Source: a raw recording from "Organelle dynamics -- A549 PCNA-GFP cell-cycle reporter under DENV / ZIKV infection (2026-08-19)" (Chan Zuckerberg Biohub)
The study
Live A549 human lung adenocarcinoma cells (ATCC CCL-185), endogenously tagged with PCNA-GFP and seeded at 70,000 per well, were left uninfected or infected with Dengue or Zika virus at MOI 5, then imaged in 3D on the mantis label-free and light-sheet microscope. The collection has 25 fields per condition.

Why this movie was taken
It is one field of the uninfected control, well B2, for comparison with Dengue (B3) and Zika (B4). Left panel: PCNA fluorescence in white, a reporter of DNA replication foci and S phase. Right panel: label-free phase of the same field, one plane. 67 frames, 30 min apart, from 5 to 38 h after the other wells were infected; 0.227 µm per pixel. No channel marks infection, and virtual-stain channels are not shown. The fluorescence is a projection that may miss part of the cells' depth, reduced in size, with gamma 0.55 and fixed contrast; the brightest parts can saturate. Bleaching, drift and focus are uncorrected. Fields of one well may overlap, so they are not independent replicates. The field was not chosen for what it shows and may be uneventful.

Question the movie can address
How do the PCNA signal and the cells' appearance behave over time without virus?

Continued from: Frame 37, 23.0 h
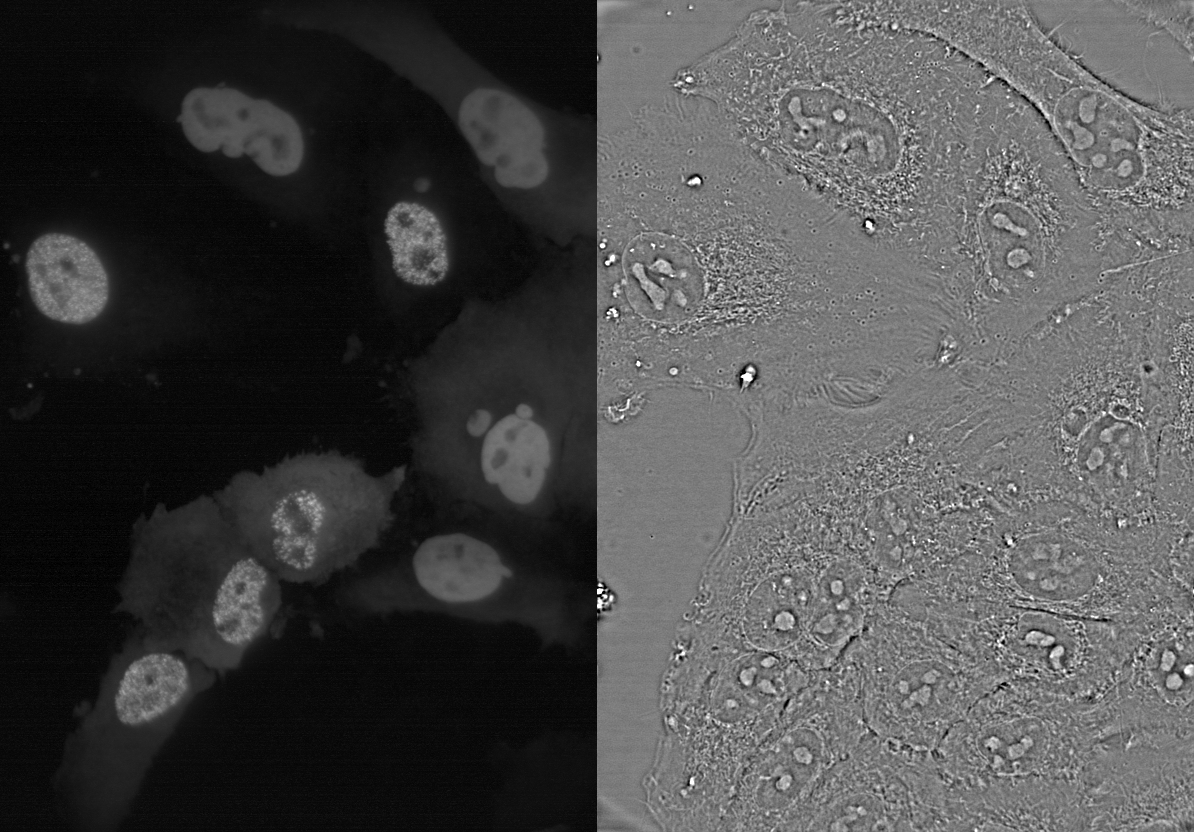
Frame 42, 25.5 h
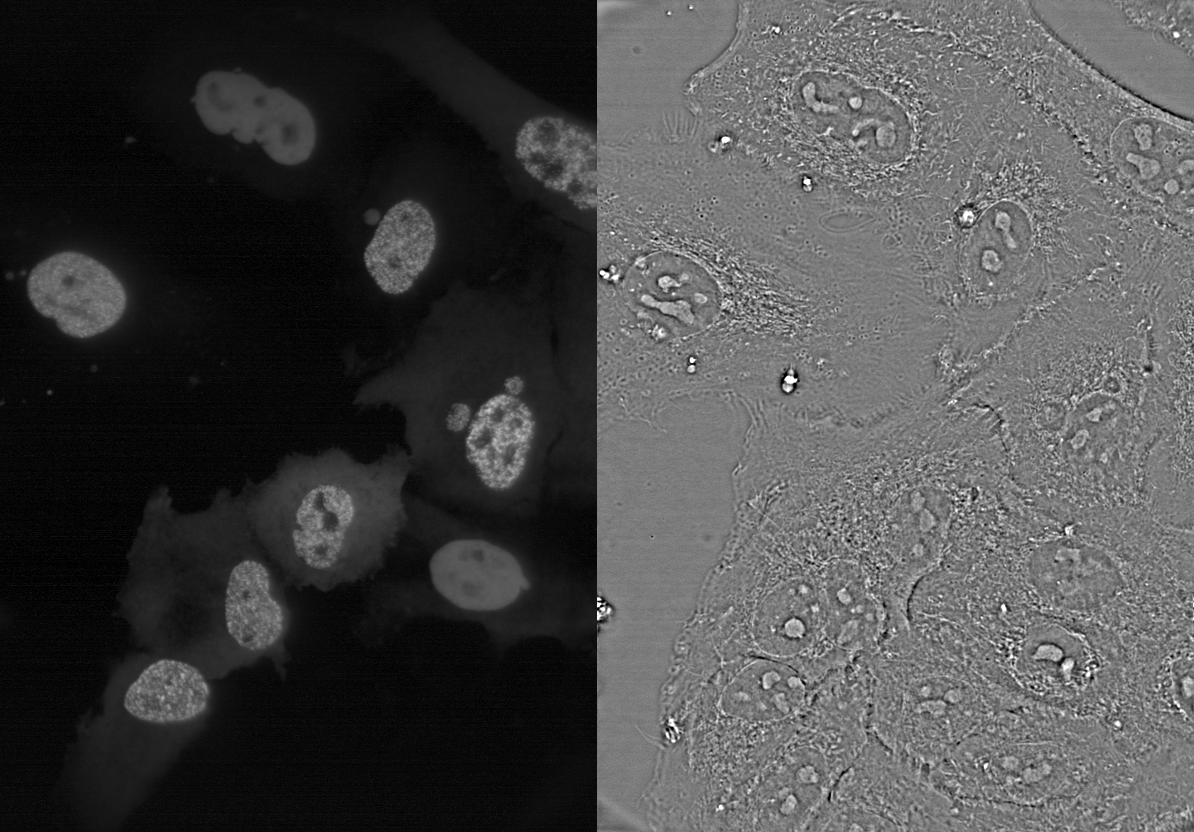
Two more nuclei enter S phase, and the micronuclei replicate at nearly the same time as their main nucleus. In the micronucleated daughter, the smaller body turns punctate first, at 24.0 h, while the main nucleus and larger body are still diffuse. By 24.5 h both of these are clustered too, about 8 h after division. Foci in the satellite bodies are strong evidence that they contain DNA and can import replication proteins. A shared cytoplasmic S-phase signal would explain the near synchrony, and the small body's lead is notable because micronuclei are known for delayed replication (PMC8080619).

The upper nucleus that moved away from its sister shows faint foci at 24.0 h and strong ones by 24.5 h, about 12.5 h after division. Its lobed sister stays diffuse at 14 h. So does the sister of the micronucleated cell, 9 h after their division, leaving seven of nine labelled nuclei with foci.

The cells that started earlier shift from coarse clusters to finer, denser foci, clearest in the replicating daughter of the first middle cell. The body beside that nucleus remains smooth and again matches a refractile sphere, as expected of a vesicle without DNA.

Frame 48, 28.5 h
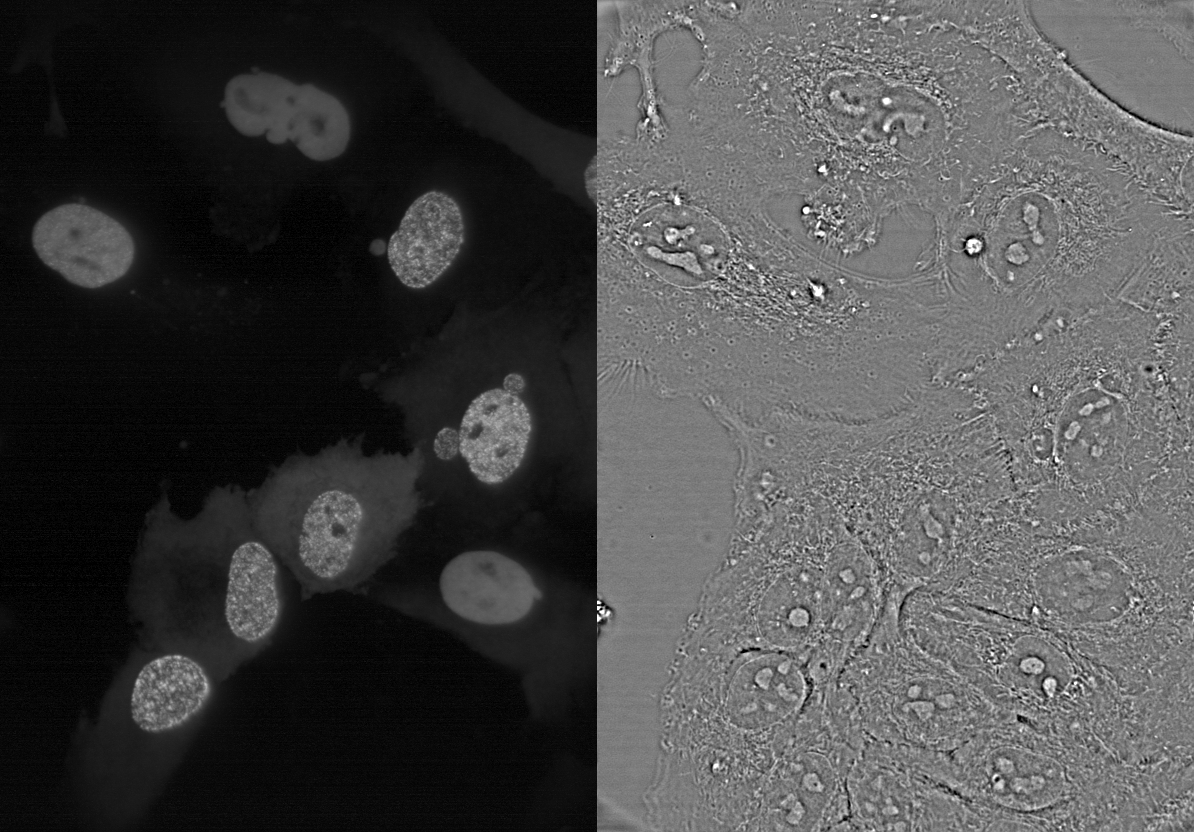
The left-edge nucleus slowly loses its replication pattern: its fine PCNA grain has been fading since about 22 h, nuclear PCNA falls with it after 24 h, and by 28.5 h only faint grain is left. Completed replication would be the simplest reading, but S phase elsewhere in this field ended with bright, coarse foci vanishing within about an hour, and none appear here. Slow, stalled or abandoned replication is therefore as likely as entry into G2, and only mitosis would settle it.

The other replicating cells move along the programme. In the daughter of the first middle cell, dense texture resolves into brighter, separate foci by 28.0 h, as does the lowest nucleus, now over 10 h into S; both are probably reaching later-replicating domains. The oldest pair and the micronucleated cell trade perinucleolar clusters for finer, more widespread foci, and the micronuclei stay punctate. The body beside the first cell's daughter stays smooth.

The lobed upper nucleus remains diffuse at 17 h, while its replicating sister has almost left view. The micronucleated cell's sister also stays diffuse, 12 h after division. An unlabelled cell rounds at the lower edge at 26.5 h, probably in mitosis.

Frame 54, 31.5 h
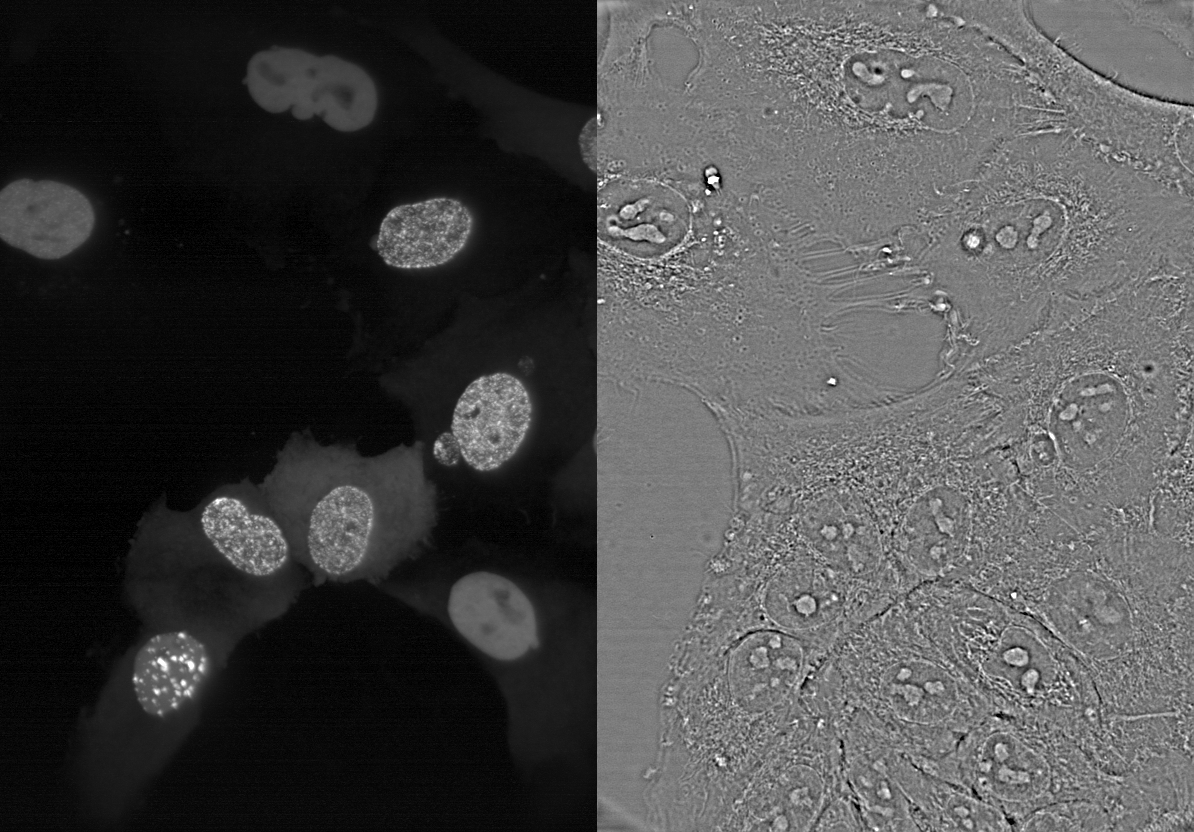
The lowest labelled cell enters an unmistakable late-S stage. Its many small foci merge into fewer, larger clusters from 30.0 h and stand out as bright spots by 31.0–31.5 h, about 13.5 h after onset, as expected when late-replicating heterochromatin domains hold most loaded clamps. The lower cell of the oldest pair is starting the same shift, with brighter foci at one indented end of its nucleus from 31.0 h. Its sister, 2.5 h behind at onset, keeps a fine pattern.

The two micronuclei diverge. The smaller one loses its diffuse PCNA from about 29.5 h but keeps sparse puncta in place to 31.5 h. Loss of the soluble pool with some clamps left behind fits envelope rupture or failed import better than movement out of the imaged depth. The other gains bright patches from 31.0 h while the main nucleus stays fine, so its small chromatin content may now follow its own timing.

The left-edge nucleus remains nearly smooth without mitosis, so its G2 assignment stays unconfirmed. The lobed upper nucleus is still diffuse 20 h after division. An unlabelled cell rounds at the lower edge at 30.5 h, probably in mitosis.

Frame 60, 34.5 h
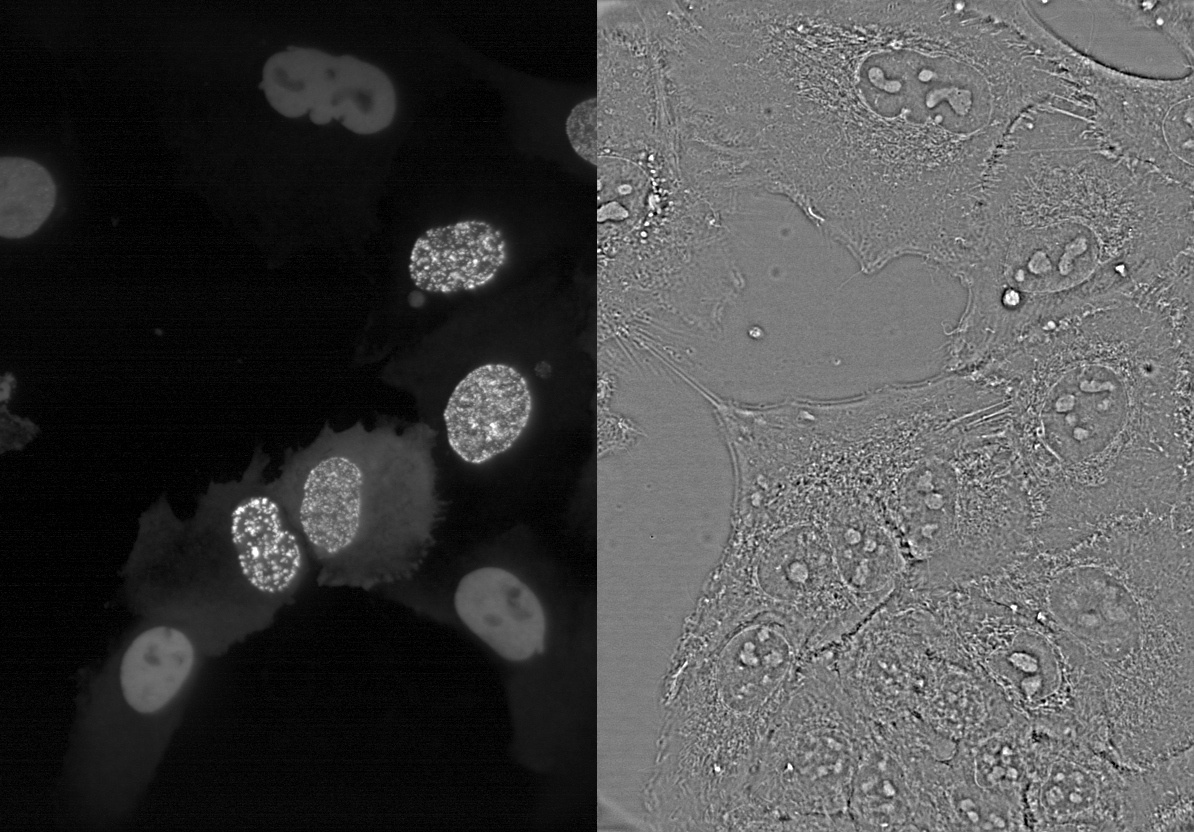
The lowest labelled cell finishes replication abruptly: its large late foci are present at 31.5 h and gone by 32.0 h, leaving diffuse PCNA around dark nucleoli. S phase therefore lasted about 14 h, and its orderly course shows that the coarse onset was replication rather than damage. It is probably now in G2, without mitosis after 2.5 h.

The lower cell of the oldest pair follows into late S, its foci merging into bright clusters by 33.0–34.5 h, while its sister stays finely patterned. The first middle cell's daughter also resolves larger foci.

The larger micronucleus collapses quickly. It is bright with foci at 32.0 h, holds only faint puncta at 32.5 h, and leaves a few traces by 33.0 h. Envelope rupture would release free PCNA first and DNA-bound clamps later, as seen here, and micronuclear rupture is frequent and usually irreversible (PMC8080619), although no envelope marker confirms it. The smaller one persists as a dim, speckled body that moves away from the nucleus, so it has not simply left the imaged depth.

At least two unlabelled cells round with apparent metaphase plates, at 32.5 and 33.5 h, and divide soon after. The upper sheet retracts by 32.0 h, reopening a large gap. The lobed nucleus stays diffuse.

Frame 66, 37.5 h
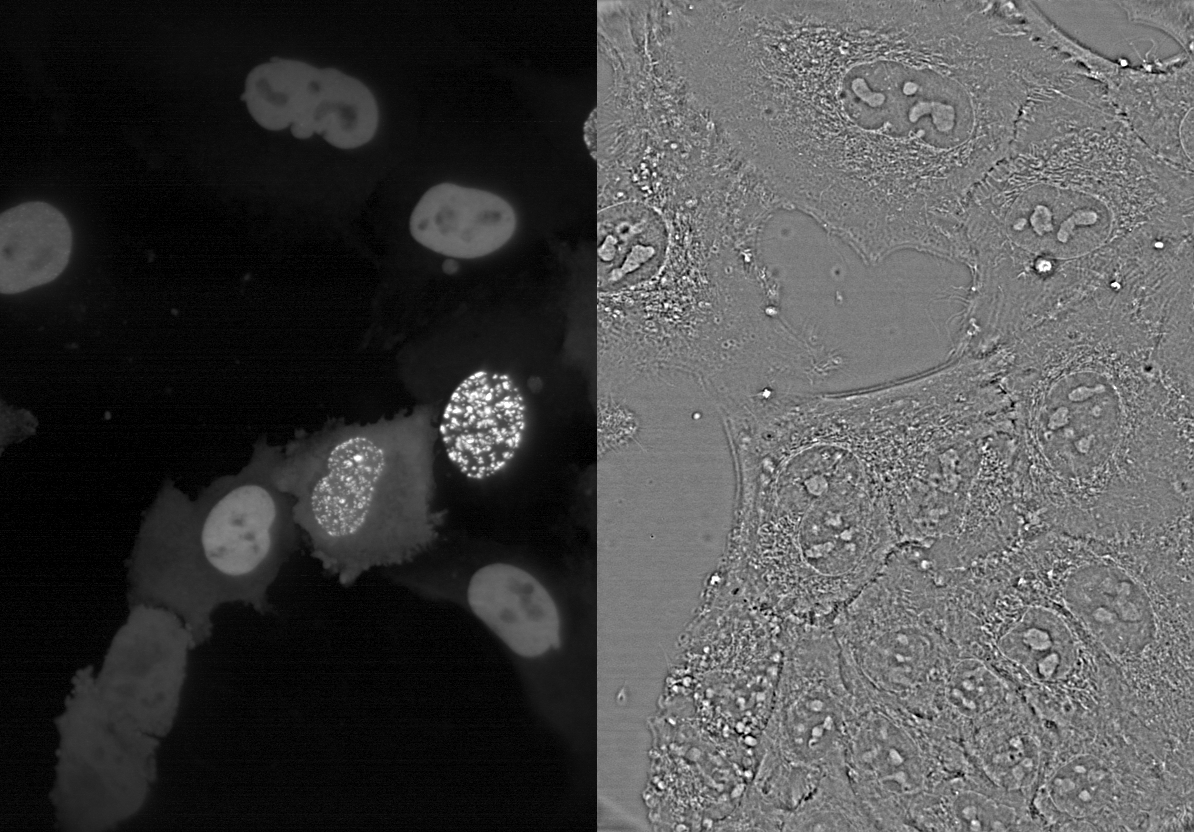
The labelled cells reach the end of their cycles in sequence. The lowest cell's nucleus stays intact until 35.5 h; by 36.0 h the cell has rounded on retraction fibres with dim PCNA throughout, so G2 lasted about 4 h. Two daughters are present at 36.5 h and re-spread by 37.5 h, with PCNA still nearly even between nucleus and cytoplasm. As this cell spread in as a probable new daughter at 5.5 h, its whole cycle took about 31 h: some 12.5 h of G1, 14 h of S and 4 h of G2.

Two nuclei finish S phase. In the lower cell of the oldest pair, clusters grow fewer and larger at 35.0 h, drop to a handful at 35.5 h and vanish by 36.0 h; the first middle cell's daughter follows by 36.5 h. Both spent about 15–16 h in S. The oldest pair's other cell and the micronucleated cell shift toward late foci, the latter strongly by 37.5 h. The smaller micronucleus remains faintly visible, with weak speckles at most.

The lobed nucleus is still essentially diffuse 26 h after division, suggesting prolonged G1 or quiescence, and the micronucleated cell's sister is also diffuse after 21 h. The left-edge nucleus has not divided about 10 h after losing its pattern, which weakens the ordinary-G2 reading.

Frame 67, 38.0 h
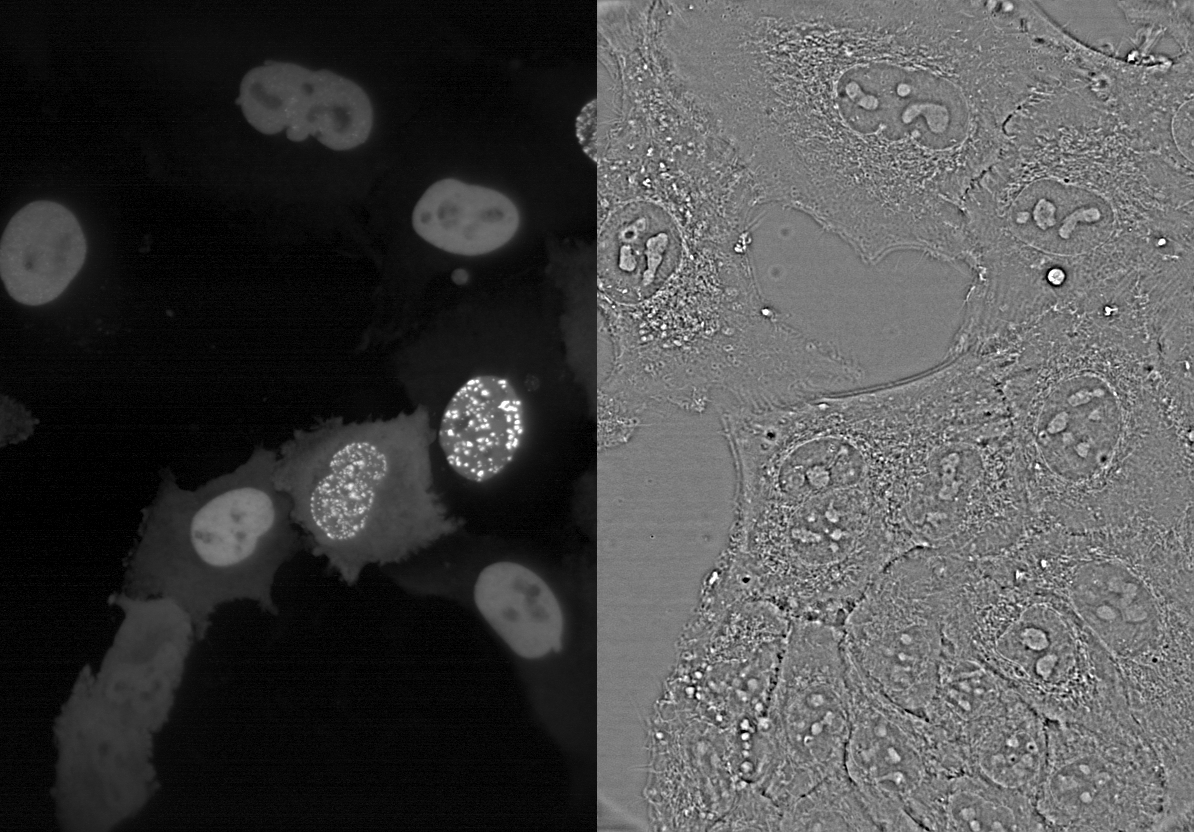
The lobed upper nucleus appears to enter S phase at last. It was smooth at 37.0 h, shows a single speck at 37.5 h, and at 38.0 h carries dozens of faint foci around its dark nucleoli, 26.5 h after division and about 14 h after its sister. This fits clamp loading at the first origins after a very long G1 or temporary quiescence. Only one frame shows it clearly, so a repair response is not excluded.

The last replicating nuclei move deeper into late S. In the micronucleated cell, 13.5 h after onset, crowded foci thin into fewer, well-separated bright clusters within 30 min, as expected when early-finishing domains release their clamps and mainly late-replicating heterochromatin remains loaded. The oldest pair's second cell, 15.5 h into S, has brighter, coarser foci in its constricted nucleus, and the lobed cell's sister, partly in view, also has coarse, bright foci. The smaller micronucleus is barely visible.

The oldest pair's first cell and the first middle cell's daughter keep smooth PCNA in intact nuclei, consistent with G2 about 2 h after S. The smooth body beside the latter stays with its refractile sphere. The newest daughters remain flat, with PCNA still nearly even between nucleus and cytoplasm. The micronucleated cell's sister and the left-edge nucleus show no clear replication pattern and have not divided, so their cycle states remain unresolved.

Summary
PCNA clamps load onto DNA at replication sites and unload when replication ends, so foci mark S phase while G1 and G2 nuclei look diffuse. Nuclear envelope breakdown then mixes PCNA through the rounded cell, and daughters rebuild the nuclear pool.

At 5 h all four clearly labelled cells were replicating. They finished S and divided out of step, at about 8, 11.5, 15 and 16.5 h, after roughly 1.5–4 h of diffuse PCNA. Most followed daughters became punctate after G1 phases of about 6–14.5 h, often starting with perinucleolar clusters, then fine dense foci, then fewer large spots; one waited about 26.5 h. Timed S phases lasted about 14 h (18–32 h), 15.5 h (21–36.5 h) and 16 h (20–36 h). One cell that spread in at 5.5 h, probably newly divided, completed the sequence and divided again at 36–36.5 h, a cycle of about 31 h. At 38 h three nuclei, one only partly in view, were in late S, one seemed to be just entering S, and two were probably in G2. Two more showed no clear replication pattern, their state unresolved. Cells without visible PCNA also divided, and the sheet opened and closed gaps.

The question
This movie answers the question partly. It clearly shows uninfected cells cycling: foci at 5.0 h, diffuse and mitotic PCNA at 14.5 h, new S-phase patterns at 23.0 h, a late-S pattern at 31.5 h, and a mixture of late S, probable S entry, diffuse nuclei and new daughters at 38.0 h. Most cells stayed spread, with intact nuclei and distinct nucleoli except around mitosis, and no clear death was seen among tracked cells. S phase was long, about twice the 7.2 h reported for HeLa by PCNA imaging (PMC3447815). Nuclei in another uninfected field of this well were also punctate for at least 12 h, so a long S phase is part of this baseline.

The limits are few labelled cells, related by descent, some leaving view, and no independent marker separating G1, G2 and quiescence. Intensity is comparable only roughly, within a cell. One field cannot set a population baseline, and no viral effect can be judged without B3 and B4.

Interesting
1. Two probable micronuclei started replicating close to their main nucleus, the smaller at 24.0 h, half an hour before the main nucleus and the larger one. They later lost PCNA, from 29.5 h and at 32.5 h, each keeping some puncta after the diffuse pool had gone. Confidence is fairly high for DNA content, moderate for rupture. Test with a DNA dye, EdU, lamin B1 and cGAS, since cGAS activation could confound viral innate-immunity readouts.

2. Sisters cleared cytoplasmic PCNA differently. Both daughters born at 8 h began G1 with PCNA almost even between nucleus and cytoplasm. One fell to about a fifth of the nuclear level by 22.5 h, while the more compact one still held about a third to a half during S, to 38 h. Differences in import, expression or cell thickness could explain this; the pattern is clear, the cause unknown. Test with import assays and volume-corrected imaging.

3. Sisters diverged in G1. The lobed upper nucleus stayed diffuse for 26 h and showed its first foci at 38 h, while its sister entered S after 12.5 h. The micronucleated cell entered S after 8 h, while its own sister was still diffuse after 21 h. In A549, about a fifth of cells switch to low CDK2 activity after mitosis, and p21-dependent quiescence follows replication stress in such p53-wild-type lines (PMC11876327), so temporary quiescence is plausible, with moderate confidence. Test with a CDK2 sensor, p21 and 53BP1 staining, and lower light doses, which would also test whether imaging lengthens S phase.

4. The left-edge nucleus gained fine foci at 19–20 h, then faded over about 10 h without late foci or mitosis. Stalled or abandoned replication is possible, since loss of PCNA can mark cell-cycle exit (PMC5464964); confidence is low. Test with EdU pulses and DNA content.

